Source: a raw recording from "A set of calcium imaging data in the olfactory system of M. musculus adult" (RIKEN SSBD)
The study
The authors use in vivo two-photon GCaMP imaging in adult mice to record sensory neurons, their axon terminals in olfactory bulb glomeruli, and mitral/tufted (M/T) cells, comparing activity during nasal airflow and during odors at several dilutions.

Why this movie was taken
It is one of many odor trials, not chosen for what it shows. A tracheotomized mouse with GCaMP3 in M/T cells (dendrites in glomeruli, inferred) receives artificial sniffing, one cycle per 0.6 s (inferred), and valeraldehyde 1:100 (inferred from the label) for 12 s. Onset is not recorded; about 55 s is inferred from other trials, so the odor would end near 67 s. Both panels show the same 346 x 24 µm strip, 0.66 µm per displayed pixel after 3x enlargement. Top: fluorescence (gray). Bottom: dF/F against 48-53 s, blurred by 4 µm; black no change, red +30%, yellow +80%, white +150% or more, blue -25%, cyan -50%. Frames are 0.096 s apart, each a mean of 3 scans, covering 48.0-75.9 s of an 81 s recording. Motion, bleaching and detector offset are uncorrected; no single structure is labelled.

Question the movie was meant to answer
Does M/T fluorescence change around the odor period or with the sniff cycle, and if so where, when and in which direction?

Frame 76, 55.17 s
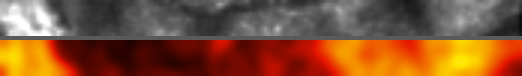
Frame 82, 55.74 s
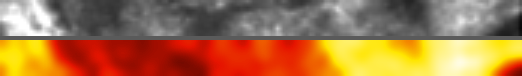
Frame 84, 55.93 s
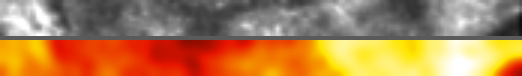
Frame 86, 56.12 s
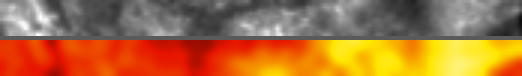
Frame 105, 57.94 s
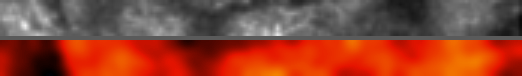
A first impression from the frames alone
Odor splits the M/T cells into two alternating groups, and the far end changes partners. Seen: before odor the far end rises weakly with the middle, about 0.1 s after the bright tuft. From the second second of odor it peaks almost with the tuft, while the middle peaks about 0.2 s later. The two states alternate: tuft and far end are high with the middle low at 57.55, 59.94, 62.33 and 65.49 s, while the middle is raised as the tuft empties at 57.94, 59.08, 61.47 and 63.86 s. My summary reports the same shift in sibling trials. Established: M/T cells of different glomeruli can prefer different sniff phases. Inference: strong receptor input advances the far end, while weaker input or lateral inhibition delays the middle. GCaMP3 kinetics and signal size could bias the lag, but the middle's lag stays similar as amplitudes fall, which argues against a simple amplitude effect.

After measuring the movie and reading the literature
Odor shifts sniff timing differently across glomeruli
In four trials of one mouse olfactory bulb strip, pentanal odor left one bright patch on its usual beat within each sniff, pulled the far end about 0.1 s earlier and pushed the middle somewhat later, so areas that pulsed together in plain air pulsed about 0.2 s apart.

The timing shift is seen and counted; its cause is untested, because receptor imaging, GABA block, other dilutions and the airflow trace are missing. Everything below concerns one field and one odor in four trials.

Mitral and tufted (M/T) cells in this strip pulse once per artificial sniff even without odor. The pulse is weak, about 5-15% of the displayed baseline, with a 0.599 s period in odor. Before odor the middle and far end rise together, and the bright tuft leads them by about 125 ms.

Valeraldehyde changes this order. From the second second the far end peaks 180-200 ms before the middle and within a few tens of milliseconds of the tuft. In two-sniff blocks the far end led middle patch 1 by more than 120 ms in 32 of 32 odor blocks and in 0 of 44 airflow blocks. The frames the first reader named show the stated alternation. After odor the split collapses, though a small far-end lead remains in two trials.

Carrying each region's pre-odor beat forward shows who moves. The far end advances in 32 of 32 odor blocks. The tuft stays within 60 ms in 32 of 32, although its pulses grow four- to fivefold. Middle patch 1 is delayed in 32 of 32, patch 2 in only 24 of 32. The fixed tuft argues against a clock slip or a general effect of pulse size. Motion is over 30 times too small, an assumed indicator model shifts phase by at most 18 ms, and three-scan averaging blurs all regions alike.

The far end's advance needs no special circuit: its odor-added component has the tuft's own timing, so strong early odor drive overtakes a weak, later airflow drive (inference). The middle's delay is open. Lateral inhibition would do it; so would late or weak input. A blood signal is not excluded either, since the added component is 4-8% of brightness in dim and bright pixels alike, which counts against a neural reading. Published work is divided: rapid juxtaglomerular inhibition is proposed to shape M/T timing, while glutamate imaging found little evidence for lateral suppression.

The core result is known. Iwata, Kiyonari and Imai (2017), the probable source but not opened, is described in a paper I opened (PMC12506969) as showing that odors shift the phase of airflow-driven M/T oscillations. Stable tufted and advancing mitral timing is known from single cells. What may be left is the delayed region between two early ones, and whether the source plots it is unknown.

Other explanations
1. GCaMP3 kinetics or pulse size, about 5%. A single-pole decay delays this rhythm by at most a quarter cycle (150 ms); time constants of 0.2-2 s span 107-145 ms. A simple cooperative-indicator simulation with a fixed-time calcium pulse of 0.5-12 units moved the phase by only -7 to +18 ms (parameters assumed, not fitted). True deconvolution was not done.

2. Motion, under 3%. Sniff-locked shift 0.04-0.05 sampled pixel (0.1 µm) predicts 0.0001-0.0006 against observed 0.022-0.087. Focus motion was not measured.

3. Hemodynamics, for the middle delay only, about 15%. Against my reading: the middle's added signal is 4-8% of brightness in all four brightness quarters and correlates with brightness (r 0.57-0.61). It does not easily give the far-end advance, whose pulses are 24-39% of baseline.

4. Detector undershoot: disfavoured, since the dark right gap shows a strong early signal and the middle's mean stays +14 to +24% above baseline.

5. Out-of-focus bleed: can explain the shared phase of far end and dark gap, but early light spilling into the middle would advance it, not delay it.

6. Saturation: up to 25% of tuft pixels in the first 1.5 s, at most 2% later, none elsewhere.

7. Averaging, display and excerpting: each frame is a mean of 3 scans (0.096 s), which blurs timing equally for every region and cannot give opposite shifts. The gamma and colour scale are fixed in time; gamma was undone. Blur and scatter mix neighbours and soften borders. The excerpt has odor and both airflow periods, so it did not select the effect.

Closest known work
Nearest opened: PMC12506969 (passages read), which reports Iwata et al. 2017 (itself not opened): odors shift the phase of the airflow rhythm in M/T cells. Same phenomenon. Left as possibly new: one strip in which one region is fixed, one advances and the region between is delayed; not known to be absent from Iwata.

PMC7378796 (passages read): in anesthetized mice putative tufted cells keep their timing with odor (160 vs 150 ms), putative mitral cells advance (207 vs 269 ms). Same: one stable and one advancing population. Differs: single cells by patch clamp; no delayed neighbour in the passages read.

PMC6597857 (passages read): artificial inhalation; M/T latencies more diverse than receptor input explains, attributed to rapid juxtaglomerular inhibition. Differs: single inhalations at 0.25 Hz, rare clean-air responses.

PMC8059884 (passages read): diversity largely present in glutamate input, little evidence for M/T suppression by lateral inhibition. Against the inhibition reading.

PMC8578712 (passages read): glutamate-receptor block weakens and delays responses by about 255 ms, so weak drive alone can be late.

PMC3610624 (abstract opening only): model of granule-cell inhibition modulating mitral timing.

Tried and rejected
Duplicate frames: none. Saturation: tuft only, mainly the first 1.5 s. Lateral drift up to about 0.3 sampled pixel (0.6 µm): too small. Motion prediction over 30 times too small. Airflow windows and blocks as null: never near -190 ms. Choice of period: absolute phases change by up to about 22 ms, directions unchanged. Folded waveforms agree with the fits. Brightness quarters to exclude a multiplicative blood signal: did not exclude it. Post-odor tuft phase is poorly determined and not used. Two papers were not in the open collection.

